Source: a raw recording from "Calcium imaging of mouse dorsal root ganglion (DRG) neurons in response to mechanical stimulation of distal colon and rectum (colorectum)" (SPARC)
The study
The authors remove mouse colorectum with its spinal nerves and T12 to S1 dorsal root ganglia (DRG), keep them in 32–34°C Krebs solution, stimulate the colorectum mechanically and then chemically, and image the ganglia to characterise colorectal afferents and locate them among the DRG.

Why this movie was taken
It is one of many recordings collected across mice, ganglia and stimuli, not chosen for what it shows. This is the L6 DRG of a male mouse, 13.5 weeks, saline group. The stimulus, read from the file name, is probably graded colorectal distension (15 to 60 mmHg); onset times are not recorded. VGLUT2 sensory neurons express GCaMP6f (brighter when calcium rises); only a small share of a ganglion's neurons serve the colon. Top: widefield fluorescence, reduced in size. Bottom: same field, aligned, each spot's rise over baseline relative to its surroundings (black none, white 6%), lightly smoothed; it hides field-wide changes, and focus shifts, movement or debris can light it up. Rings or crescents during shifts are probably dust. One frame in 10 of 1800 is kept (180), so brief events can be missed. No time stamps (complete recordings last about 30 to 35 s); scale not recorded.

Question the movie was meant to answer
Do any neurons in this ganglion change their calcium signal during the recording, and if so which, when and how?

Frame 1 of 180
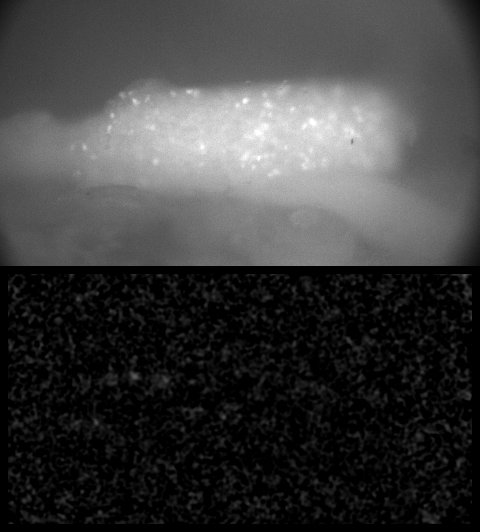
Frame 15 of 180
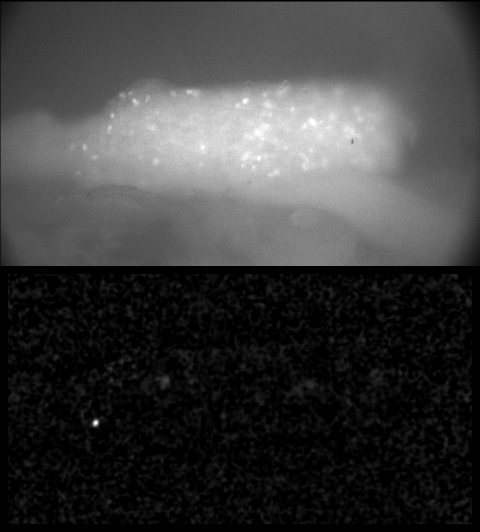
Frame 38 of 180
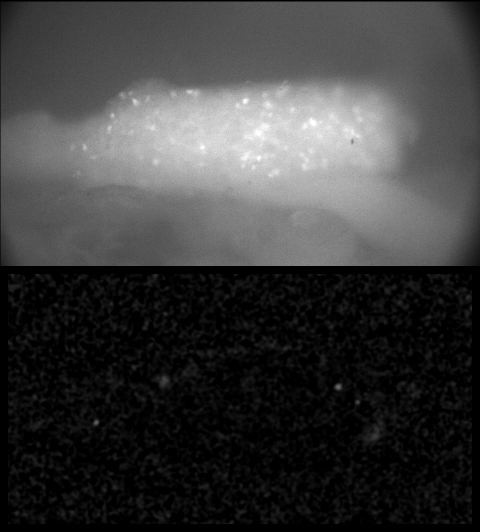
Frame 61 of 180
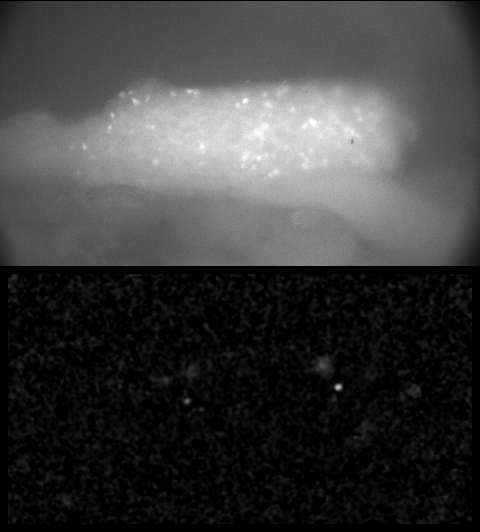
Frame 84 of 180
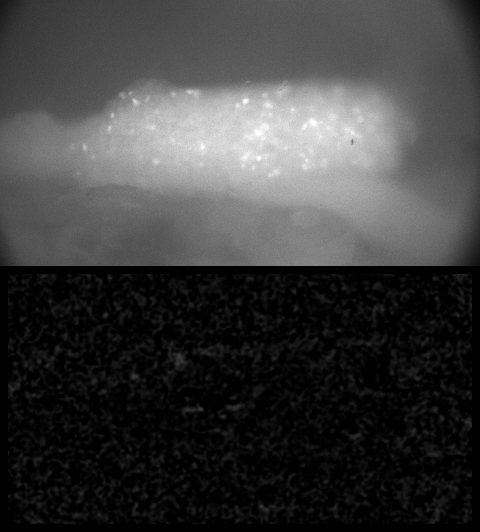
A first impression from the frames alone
One soma fires in four episodes that stop on a regular 39-frame clock, although their onsets are irregular. The frames and notes show one fixed soma with raised GCaMP6f signal at about frames 24-39, 51-78, 110-117 and 127-156. It stops near frames 39, 78, 117 and 156, spaced about 39 frames, or roughly 7 s if the recording is complete. Onsets relative to those stops vary widely. Spontaneous bursting should not give regular ends with irregular starts, but release of timed pressure steps would. The first episode is weak and late, and the last is strong and still rising in raw fluorescence until about frame 155, so the cell shows little adaptation. By inference this is a slowly adapting, pressure-graded afferent, probably colonic. Pressure was not recorded.

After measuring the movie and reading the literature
A gut neuron's bursts end on the stimulus clock
One sensory neuron brightens four times and stops each time on a 39-frame beat, and at the three stops where tissue release could be seen it matches the release, as expected if timed inflation of the attached bowel drives it; no pressure record exists to prove that.

No pressure log, sham run or retrograde label is available, so what drives this cell is inferred. The pattern itself is seen.

One soma in an L6 ganglion brightens four times. All 4 of 4 episodes end on a 39-frame beat, at frames 38, 78, 117 and 156, while onsets fall irregularly at 26, 52, 111 and 128. Of 1,347 period and offset pairs tested, a period of 39-40 starting at 39 fits best. The beat is rare: of 56 candidate spots, only this soma and one diffuse glow fall at all four ends, and one more at the last three.

The beat appears to belong to the stimulus. Inflating the bowel pulls the ganglion, and the shift can be measured from the edge of the illuminated field. Tissue release is visible at three of the four ends, and all three match the cell within about a frame. A second distension run has the same 39-frame tissue clock, displaced in time, and this soma falls at 3 of its 4 ends; the fourth is defocused. In a flow recording the soma is active but keeps no such beat. The authors used program-controlled 5-s steps of 15, 30, 45 and 60 mmHg. Movement alone is unlikely: in the second episode the cell rises 16 grey levels, against a maximum of 2.9 for 98 spots, with about one pixel of movement.

The irregular starts are only partly explained. Steps 2 and 4 follow visible movement closely. Step 1 lags by about 16 frames, perhaps because it is near threshold. In step 3 the large movement is about 20 frames late and the cell follows it, which suggests late filling. Against that, a one-pixel shift was present from frame 97 while the cell stayed silent, and another cell rose near the predicted start.

Pressure grading and low adaptation are untested: the third response averages less than the second, and the last is a plateau rather than a clear rise. The cell is probably colorectal, but another stretched tissue is not excluded. In other animals the tissue clock repeats at about 33 frames, but step-locked cells were few: 2 of 14 spots at three ends in one mouse, and 1 of 14 in the other.

Step-following colorectal afferents are catalogued in hundreds by the source paper and its 2019 predecessor. The result is ordinary. What remains is practical: large tissue shifts help to recover missing step times in these files.

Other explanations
1. Motion or focus artefact, about 0.03. For: large shifts and defocus at 107-116 and 127-155, when many spots light up. Against: step 2 gives +16 grey levels, maximum 2.9 among 98 spots, with about 1 px of movement that is gone by frame 65 while the signal rises on to 78; the soma is compact in raw crops.
2. Spontaneous bursting with a regular off-time by chance, about 0.01. For: only four cycles, and the period was chosen after seeing them. Against: 3 of 3 visible tissue releases match; second run 3 of 4; beat absent in shear.
3. Afferent of other tissue tugged by the preparation, about 0.15. For: the ganglion moves, and no retrograde label exists. Against: strong step 2 response with little ganglion movement; response in a luminal-flow run. Not excluded.
4. Delayed or variable neuronal latency in step 3, about 0.3. For: about 1 px of tissue shift is already present at 97-106 with the soma silent, and (104,125) rises from about 85, near the predicted start. Against: large shift and a second spot are both late.
5. Step 1 lateness as threshold versus slow filling: undecided.

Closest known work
Nearest: PMC7991386 (opened), same group, VGLUT2-GCaMP6f mice, stimulus and ganglia; 456 colorectal neurons from 12 mice classified by response to the same steps. PMC6513768 (opened in parts): 791 lumbosacral colorectal afferents, 718 in L6, same pressure steps of 5 s and shear; different microscope and 100 frames/s. Left as new: only the description of this one cell, and that tissue shift recovers missing step timing in these files. Neither is a new biological finding. Other hits were seen only as search results.

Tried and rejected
PROCESSING: the lower panel is smoothed in space and time and could shift edges, so onsets and sizes come from the raw top panel. Time smoothing was light (SD 0.6 frame for ends; 1 for steepest falls). No duplicated frames, residual shift 0.5 px or less, 0.05% near saturation. Background noise in neighbouring kept frames has lag-1 correlation -0.14, so no sign of frame averaging. Keeping one frame in 10 can hide brief events and limits timing, but cannot create four plateaus of about 10 to 30 frames. Spatial averaging over the soma disc is common to all controls.

AGAINST MY READING:
- Tissue moves about 1 px at 97-106 while the soma is silent, as much as in steps 1 and 2. About 1 px of drift also persists after 158 with no step, so small shifts are not a dependable stimulus marker.
- Step 2's displacement disappears at about 65, mid-response.
- The cell at (104,125) rises from about 85, near the predicted step 3 start, but does not keep the beat.
- Step 3's mean response is smaller than step 2's (13.0 versus 16.1), which does not show grading; the step was short.
- Step 1 lags tissue movement by about 16 frames.
- lyr2_1's last step: the soma fails to fall clearly (1.3), with strong displacement and defocus.
- Mouse 20200930: 0 of 14 spots fall at all four ends. Mouse 20200322: 2 of 14 at three ends, on a schedule inferred from faint motion; a check gave mixed timing there.
- Low-threshold region detection was swamped by spots lit by focus shift.

